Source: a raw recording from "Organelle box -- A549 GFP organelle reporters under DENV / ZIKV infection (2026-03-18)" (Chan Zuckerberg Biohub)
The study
Live human lung adenocarcinoma cells (A549), each well carrying one of six GFP-tagged organelle markers, were imaged in 3D on a spinning-disk confocal under four conditions: two uninfected replicate wells, Dengue virus and Zika virus. With this marker there are 18 uninfected, 9 Dengue and 9 Zika fields.

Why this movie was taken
It is one field of uninfected control well B6, part of a systematic collection for comparison with infected wells; it was not chosen for what it shows. Left: GFP-tagged RAB11A, a marker for recycling endosomes, as a maximum projection that may not span the cells' whole depth, reduced in size, with gamma 0.7 and fixed contrast; the brightest parts can saturate. Right: label-free phase of the same field, one plane, reconstructed from brightfield. Scale 0.353 µm per pixel. There are only 4 frames, at 0, 6, 12 and 18 h after the first, so cells can move, divide or detach unseen between them. No correction for bleaching, drift or focus was added. No virus channel or nuclear marker is shown. Fields of one well may overlap and are not independent replicates.

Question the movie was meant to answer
Without virus, how do the cells and the distribution and brightness of the RAB11A signal look over 18 h, and what, if anything, changes?

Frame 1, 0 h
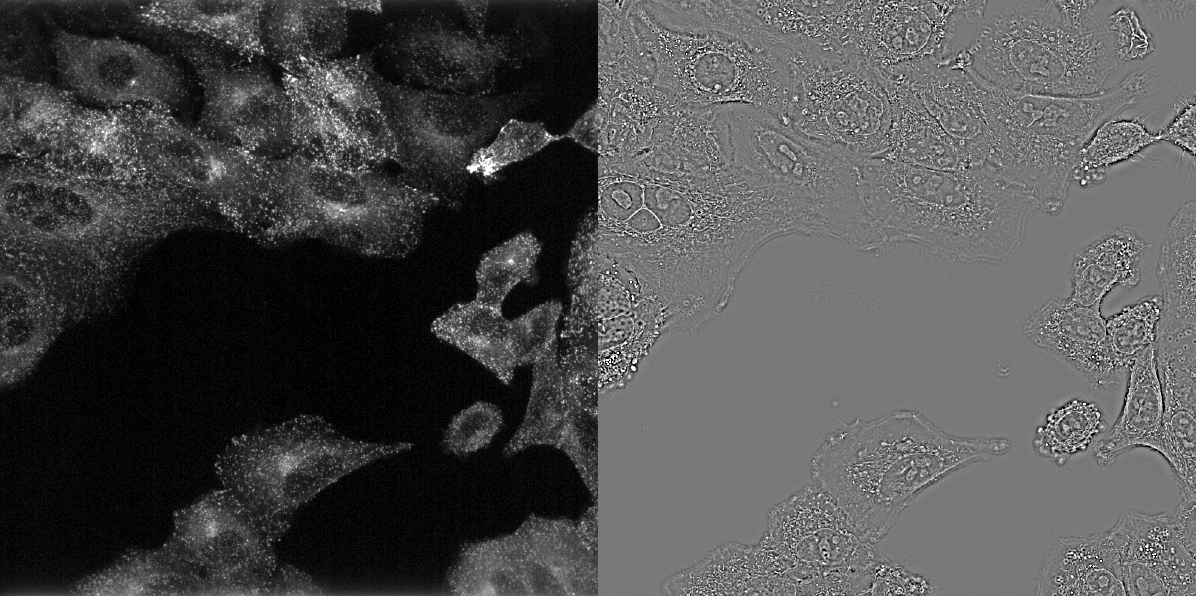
These A549 lung epithelial cells carry GFP on RAB11A, a small GTPase that marks recycling endosomes. Membrane proteins taken up from the surface, such as transferrin receptor and integrins, pass through this compartment and return to the plasma membrane. In other cells, RAB11 membranes cluster near the centrosome and send carriers outward along microtubules. Dengue and Zika remodel host membranes, so this uninfected well shows how much the compartment varies without virus.

At the start the cells are attached and mostly spread, forming islands with lamella-like free edges around bare substrate. RAB11A appears as many small puncta reaching the cell margins over a weaker haze, probably cytosolic GTPase plus out-of-focus endosomes. Several cells add a brighter patch beside the dark nucleus, consistent with a pericentrosomal recycling compartment, though no centrosome marker confirms it. Brightness differs widely between neighbours, perhaps through expression level or cell thickness.

One narrow cell concentrates RAB11A strongly at one end and joins its neighbour by a thin strand, possibly a late division bridge or merely a stretched contact. A large cell has closely apposed nuclear profiles, suggesting multinucleation. A small, compact, granular cell stands alone; it may be poorly spread, recently divided or stressed.

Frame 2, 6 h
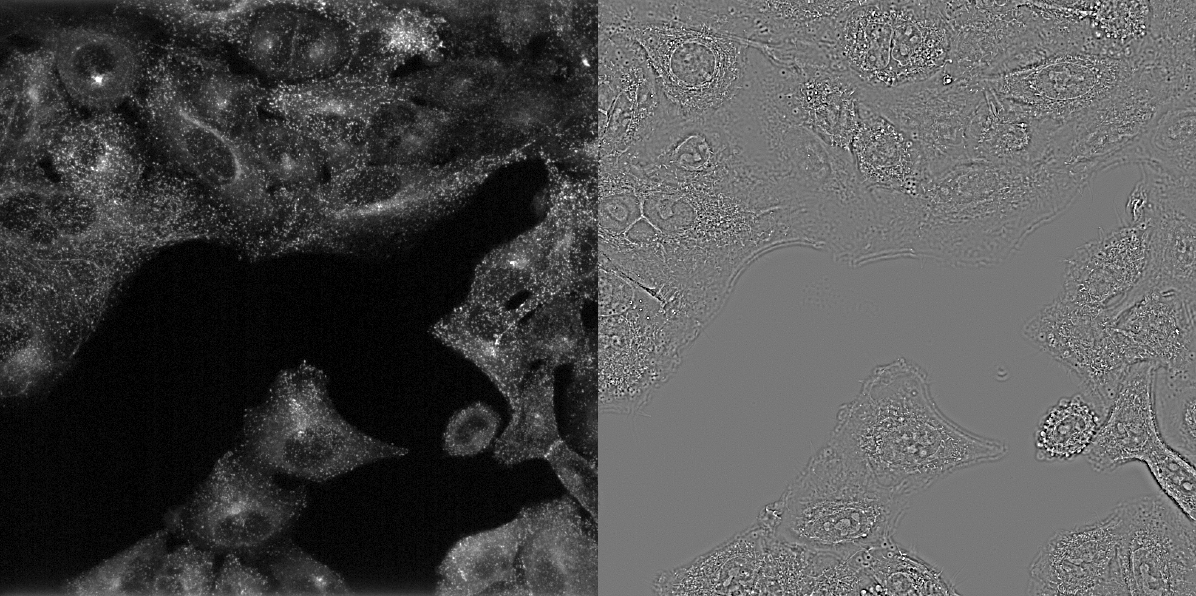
The cells kept spreading and rejoining, covering bare substrate that fell from about a third to a quarter of the field, while RAB11A stayed punctate: uninfected cells rearrange substantially in 6 h without overall loss or collapse of the compartment. The right-hand island flattened, leaving small gaps; where a notch between two already touching cells closed, RAB11A lines a short stretch of their contact, perhaps delivering membrane and adhesion proteins. The upper island now bridges the former gap, and its thin front contains few puncta, probably because there is little cytoplasm for endosomes. The lower motile cell pushed out a broad lobe, and its RAB11A patch, already on the side of the wider lamella, now faces the lobe, consistent with reorientation toward the protrusion.

One upper-left cell had a small RAB11A focus beside its nucleus at 0 h; the focus has grown from about 3 to 12 µm² and is plausibly pericentrosomal. Nearby, where a single large nucleus lay at 0 h, two nuclei now abut, each with its own patch and with a RAB11A line between them. Nuclear division between frames is likely; whether cleavage separated two daughters is unclear.

The strongly polarised narrow cell cannot be traced, leaving its strand unresolved. The compact granular cell barely changed, making poor spreading or stress likelier than recent division.

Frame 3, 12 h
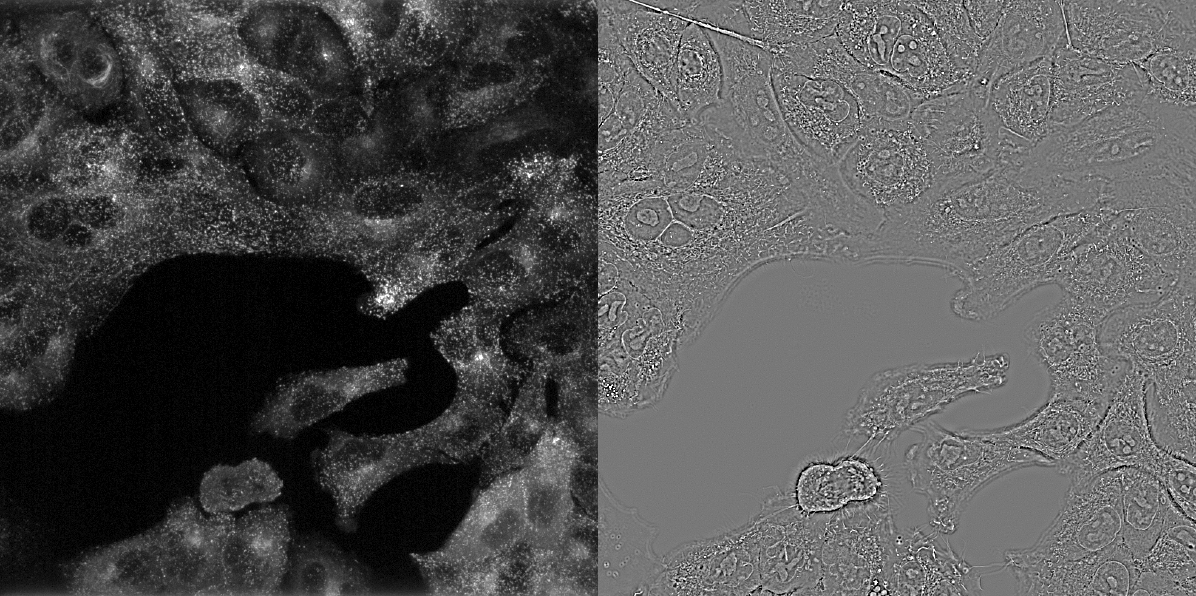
The cells kept migrating and joining, leaving about a sixth of the field bare, and division is now evident. The upper and right islands have merged, and at their shared margin a blunt protrusion is packed with RAB11A puncta. The earlier thin front held few, so endosome supply varies between protrusions, perhaps with thickness or local recycling of integrins. An elongated cell, probably the former lower motile cell, has a broad, ruffled end toward the right island and retraction fibres behind. In the lower-left corner, a very thin lamella with little RAB11A enters from outside the field.

The upper-left cell that had one nucleus and one compact focus has probably divided: two smaller nuclei lie there, separated by a cell boundary. RAB11A now curves around the outer side of each nucleus instead of forming one focus, so the compartment was split and redistributed.

Below the elongated cell, a rounded cell pinches at its waist, most likely in cytokinesis. In other cells RAB11 vesicles enter the cytokinetic bridge and support abscission (PMC8933627), but here RAB11A is mostly haze with faint puncta and no clear furrow enrichment.

The compact granular cell is gone from its place, where two spread cells joined by a process now lie; it may have spread or divided, although replacement is possible. The left cell's three apposed nuclear profiles persist, supporting multinucleation. The brighter lower-right cells were already hazy and have spread inward.

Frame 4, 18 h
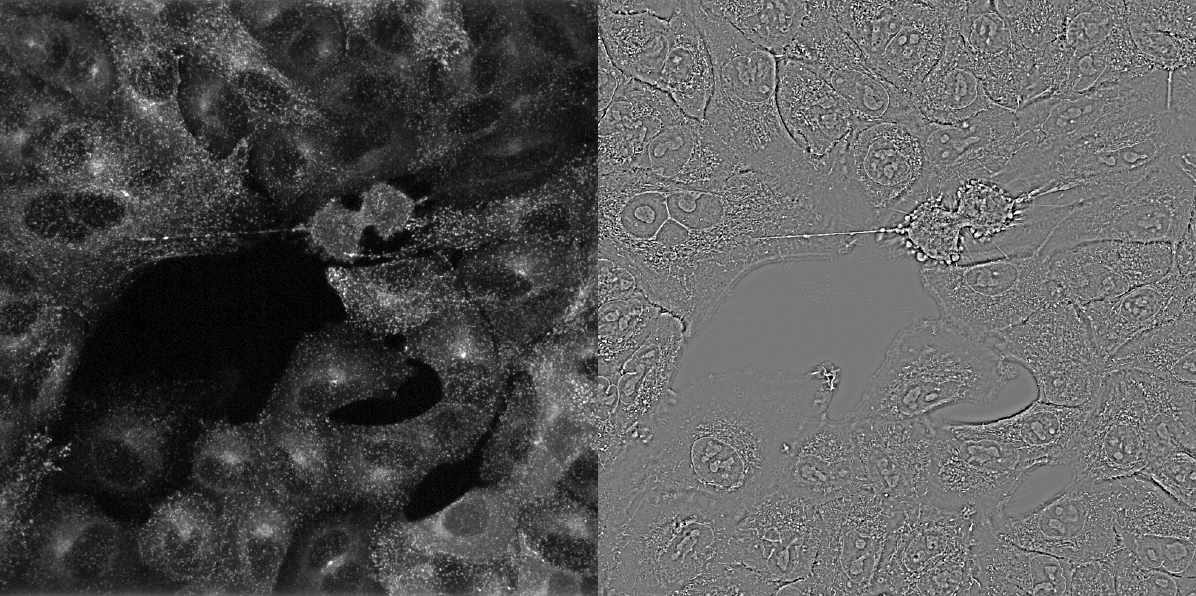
The cells kept closing the bare area, now only about 6% of the field, and the rounded cell seen at 12 h probably finished dividing. Two spread neighbours lie near its site, each with a juxtanuclear RAB11A patch, so daughters may have rebuilt their recycling compartment within 6 h; abscission was not captured. The upper-left pair gives clearer evidence: the two nuclei remain side by side, and the crescents of 12 h have been replaced by a compact focus on the outer side of each. In the lower left, a large, flat cell, its margin already inside the field at 12 h, has spread in and covers much former bare substrate.

Where the upper island's front cell lay, probably that same cell has rounded into two joined, blebbing lobes, leaving retraction fibres tens of micrometres long. Late cytokinesis is most likely, although apoptotic blebbing is possible. Its juxtanuclear patch is gone; RAB11A is hazy with fine puncta and no obvious furrow band.

The elongated motile cell, if traced correctly, spread and joined the right island, enclosing a crescent of substrate. It has a small perinuclear RAB11A focus and sparse peripheral puncta, while a neighbour, possibly the cell with the blunt protrusion, has dense puncta along its free edge.

The left cell's three apposed nuclear profiles persist, supporting multinucleation. Without virus, RAB11A stays broadly punctate over 18 h, with puncta density and mean signal nearly unchanged and no field-wide collapse.

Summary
RAB11A helps return internalised membrane and receptors to the cell surface; these A549 cells carry it on scattered endosomes and often in a patch beside the nucleus, probably near the centrosome. At 0 h, islands of spread cells surrounded bare substrate, with puncta reaching many cell edges. By 6 h the islands were spreading together, a motile cell's RAB11A patch faced its new lobe, and two abutting nuclei had replaced one in the upper island. By 12 h the upper and right islands had joined, a blunt protrusion was rich in puncta, an upper-left cell had probably divided, and a waisted, rounded cell, probably in cytokinesis, showed mostly diffuse signal. A flat cell's margin had entered at the lower left. By 18 h that cell had spread over former bare substrate, which had fallen from about a third to 6% of the field. Spread cells with juxtanuclear patches lay near the rounded cell's site, and another rounded, blebbing pair was probably dividing. Migration, spreading and division probably account for most of the rearrangement.

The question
Mostly answered for this field. Without virus, most cells stayed attached and spread, and the field became more crowded. RAB11A remained punctate: detected puncta stayed at 7.0 to 7.4 per 100 µm² of cell and mean signal within 9%, with no field-wide loss, collapse or aggregation. Puncta became slightly less contrasted against the haze, but this also happened in two other uninfected fields and one field each of Dengue and Zika, so it is not a virus-specific measure; crowding, focus and bleaching are not separated. The clearest changes were local: a patch facing a lobe (6 h), a puncta-rich protrusion (12 h), hazier signal in rounded cells (12 and 18 h), and one focus giving way to two across a probable division (6 to 18 h). Brightness varied widely between neighbours. A few uninfected fields at 6 h intervals cannot establish the normal range or recycling rates.

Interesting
First, the left cell keeps three closely apposed nuclear profiles, divided by Y-shaped boundaries, in all frames. Similar clustered nuclei occur in both other uninfected fields viewed, so the feature is not unique to this cell. They could be nuclei left by failed cytokinesis or fusion, or lobes of one nucleus. The abutting pair that appeared in the upper island by 6 h shows that nuclei can come to lie this way within hours. DNA, lamin and membrane labels would tell separate daughters from one binucleate cell.

Second, the upper-left cell suggests how the compartment is inherited: one compact focus that enlarged by 6 h, crescents around two nuclei at 12 h, and one focus beside each at 18 h. In HeLa cells the RAB11 effector FIP3 is cytosolic at metaphase and returns to centrosomal membranes in anaphase (PMC3310825), so dispersal and reassembly would fit. Yet haze in the rounded pairs may partly come from rounding, and a lobed, probably dividing pair in another uninfected field kept bright puncta and patches. Confidence is moderate for division and inheritance, low for dispersal; minute-scale 3D imaging with tubulin and DNA markers would test it.

Third, the blunt protrusion at 12 h is rich in puncta, whereas the upper island's thin front at 6 h is poor. Recycling may feed some protrusions more than others, or thickness may explain it: haze is also several times stronger in the blunt one. Confidence is low; normalise to a cytoplasmic volume dye, track integrin recycling, and inhibit RAB11A.

